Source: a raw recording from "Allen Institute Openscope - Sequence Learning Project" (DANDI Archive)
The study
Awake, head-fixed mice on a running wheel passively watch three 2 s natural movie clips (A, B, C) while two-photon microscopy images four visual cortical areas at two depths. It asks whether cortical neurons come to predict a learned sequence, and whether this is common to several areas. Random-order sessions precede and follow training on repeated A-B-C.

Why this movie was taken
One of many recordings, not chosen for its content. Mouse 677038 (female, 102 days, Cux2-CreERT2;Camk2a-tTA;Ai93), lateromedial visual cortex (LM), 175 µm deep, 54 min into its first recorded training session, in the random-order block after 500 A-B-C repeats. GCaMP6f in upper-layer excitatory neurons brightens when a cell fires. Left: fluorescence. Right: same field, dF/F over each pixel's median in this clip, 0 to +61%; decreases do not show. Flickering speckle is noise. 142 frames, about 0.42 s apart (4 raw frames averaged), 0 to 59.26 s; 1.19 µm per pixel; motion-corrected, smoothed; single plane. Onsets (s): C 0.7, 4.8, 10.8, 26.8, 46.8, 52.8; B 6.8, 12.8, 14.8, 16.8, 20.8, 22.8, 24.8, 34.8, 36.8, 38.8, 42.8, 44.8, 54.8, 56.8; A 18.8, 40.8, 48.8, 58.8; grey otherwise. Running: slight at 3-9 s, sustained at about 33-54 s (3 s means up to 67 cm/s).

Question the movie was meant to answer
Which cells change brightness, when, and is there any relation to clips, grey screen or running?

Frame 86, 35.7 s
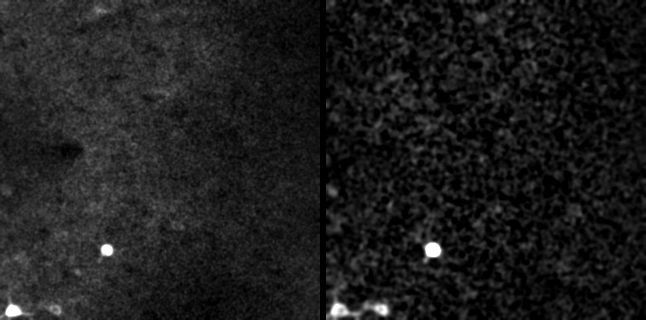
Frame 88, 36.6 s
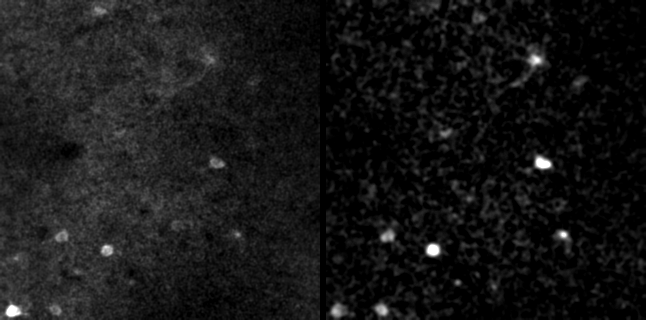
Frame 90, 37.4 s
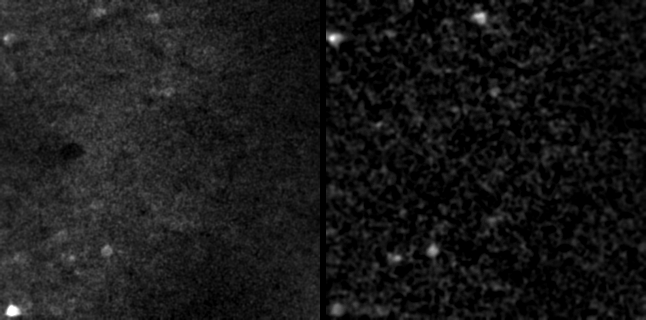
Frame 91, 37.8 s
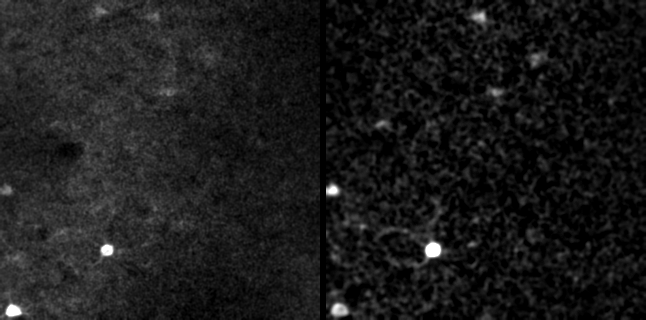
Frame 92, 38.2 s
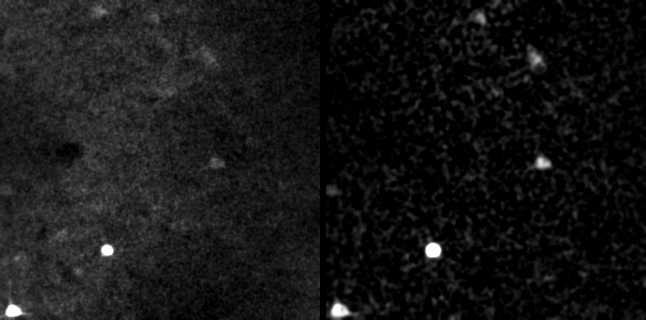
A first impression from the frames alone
Within running, the B cells respond least to the only B that follows A, the trained order. Seen: with the mouse running, the lower-left neuron flares to saturation about 1 s into the Bs that follow grey (35.7 s) or another B (37.8, 39.9, 45.8 s). In the B that follows A (onset 42.8 s) it reaches only about a quarter of that, later (44.1 s), and the late-B group is weak (44.6 s). Established: the mouse had just had 500 A-B-C repeats, and predictive-coding accounts allow a smaller response to an expected image. Inference: the notes called this trial variability, but it falls on the one trained transition of the running bout. Simple adaptation to repeated B would predict a larger response after the break given by A. It is not a general loss: the left-edge soma and the neighbouring lower-left pair are intense in the same B. One trial only; momentary speed, gaze or chance could explain it.

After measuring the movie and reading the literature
One cell's weak reply, not proof of expectation
While the mouse ran, one visual-cortex neuron that lit up strongly in four of five showings of clip B lit up weakly in the one that followed clip A as in training, but most neighbouring cells and other trained transitions did not consistently shrink, so a single weak trial is no evidence of learned expectation.

The decisive test, many Bs after A matched for speed and gaze, in the same cells before and after training, cannot be run here. There is one B after A in the running bout.

A lateromedial-cortex neuron is silent in nine showings of clip B and fires in five during a running bout. Four of the five reach about 150% dF/F and clip the display. The one after A reaches 41%, about a frame late, with a 2 s mean of 10% against 78-100%. ROI size, motion and dimming are excluded; averaging four raw frames shifts a brief event's mean by a fraction, not eightfold. This is seen.

It does not extend to 'the B cells'. Two of nine B-active cells drop selectively. The central-right and lower-right somata are second lowest of five after A, but lower still in a B after B. Two others are largest after A. The field mean is lowest after A with the neuron included, and second highest without it.

Nor is A-B the only trained transition of the bout. C after B at 46.8 s gives the C neuron 140%, against 39-48% at four Cs after grey, though running differs. Against my reading, that neuron is silent at the one C after B with the animal still, and B after A while still is also the weakest. A context effect in single cells is therefore not excluded.

Across all three trained transitions in the five post-training movies, responses were lower in 8 of 14 strata (p = 0.18), and in 4 of 10 without this movie (p = 0.43); before training, 1 of 2. Four other movies contain B after A, with ratios 1.78, 1.07, 0.71 and 0.88. The next day the lower-right soma gave its strongest response of five to B after A, the mouse still. These tests use field means and could miss an effect in few cells. Before training, the central-right cell ranged from 7 to 68% across six Bs with no A before them, so such variation needs no training.

I commit to ordinary gain variability of a movie-locked episode during running (about 75%, inferred; cause untested). Stimulus history without learning (11%), gaze or arousal (8%) and learned expectation (5%) remain. Variable-gain episodes in movie responses are published (PMC8397750). Larger responses to unexpected gratings are published too (PMC9981605), while a layer 2/3 sequence study found no significant substitution response (PMC10849505). No paper on this dataset was found. What is left as new is one weak trial in two cells.

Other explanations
1. Stimulus history without learning (the preceding clip leaves suppression or fatigue): about 11%. For: late and small response; C neuron silent at C after B when still; the lower-left cell's activity runs 0.4 s into A (77% at 41.2 s). Against: it was at baseline (0%) before the B; C neuron is strongest after B when running; one trial each.
2. Momentary gaze, pupil, speed or arousal: about 8%. For: the cell is silent when still, so gain is state-dependent. Against: 3 s mean speed is similar (59 cm/s at 42-45 s; other running-B bins 28-67). Gaze and pupil unavailable: untested.
3. Learned expectation: about 5%. For: lower-left and upper cells fall at a trained transition; 8 of 14 post-training strata are lower; B after A while still (20.8 s) has 0 active cells and is lowest of 7 (ratio 0.76) or, counting the two Bs at 54.8 and 56.8 s, of 9 (0.60). Against: 8 of 14 is near chance (p = 0.18; 0.43 without the main movie), before training 1 of 2 strata is lower; 2 of 9 running B cells are largest after A; B-C in running is not suppressed. Next day (still), B after A gives central-right 15% (other Bs 0, 18, 17, 2) and lower-right 17%, its highest of five. Learning itself is untested.
4. Artefact: below 1%. Averaging 4 raw frames: simulated sampling phase changes a brief event's peak 1.6-fold (0.81-1.31) and its 2 s mean only 0.36-0.42, not 8-fold. Single plane, no projection. Clipping hides the true size of the strong peaks, not the drop. The 59 s excerpt cannot make the drop but leaves one informative trial, so chance selection matters.

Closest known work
Nearest: PMC8397750 (opened, passages read): mouse V1 L2/3, repeated natural movies; sparse episodes precisely timed in the movie but unstable in gain across weeks, with high trial-to-trial variability acknowledged. Same: time-locked episode of variable gain. Differs: V1, GCaMP6s, no sequence training. Left as new: only one LM cell with one weak trial, not a finding.
PMC9981605 (opened): mouse V1 GCaMP6f; larger gain to unexpected than expected gratings. Same direction as claimed. Differs: many trials, gratings, V1.
PMC10849505 (opened): L2/3 V1 after multi-day ABCD training; no significant error response to substitution, but omission effects. Differs: V1, flashed sequence.
PMC8967903 (opened): locomotion changes activity and coding across mouse areas including LM. Differs: population statistics.
PMC7411161 (opened): macaque, fixed versus random image sequences, fMRI.
PMC12803279 (abstract opening only): global context suppresses expected stimuli in V1; not opened.

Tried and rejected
Clipping, ROI size, motion, dimming and sampling phase as causes: rejected.
Pooled B-after-A permutation (main movie in two segments plus four others): mean log ratio -0.06, one-sided p = 0.31; without the running bout p = 0.44. A post-hoc subset (this bout plus rec_16015348) gave p = 0.03; discounted, because it is one of four subsets tried, is driven by the lower-left cell and by the first B of a clip with 0 active cells, and the second B after A there ranks 4 of 8.
All trained transitions: a check, null. Individual strata range from 0.29 to 1.79, single trials each, with ROIs picked by maximum brightness and cells treated as one field mean, so it is a weak test that could miss an effect limited to few cells.
Pattern correlation: the B at 42.8 s is the odd one with the lower-left cell included (0.24-0.51 with other running Bs, against 0.79-0.92 among them); without that cell it is not (0.19-0.69, against 0.36-0.72).
Same-mouse fields registered: lower-left cell refound next day (r 0.94) but not before training (r 0.15, no soma). Next day it was active at 14.3-14.7 s (end of A) and 17.2-18.1 s (a B after grey, 29%), and gave 3% at B after A but also 4, 5 and -1% at the other Bs: uninformative.
Positive control: the same traces readily show strong B, C and A responses.

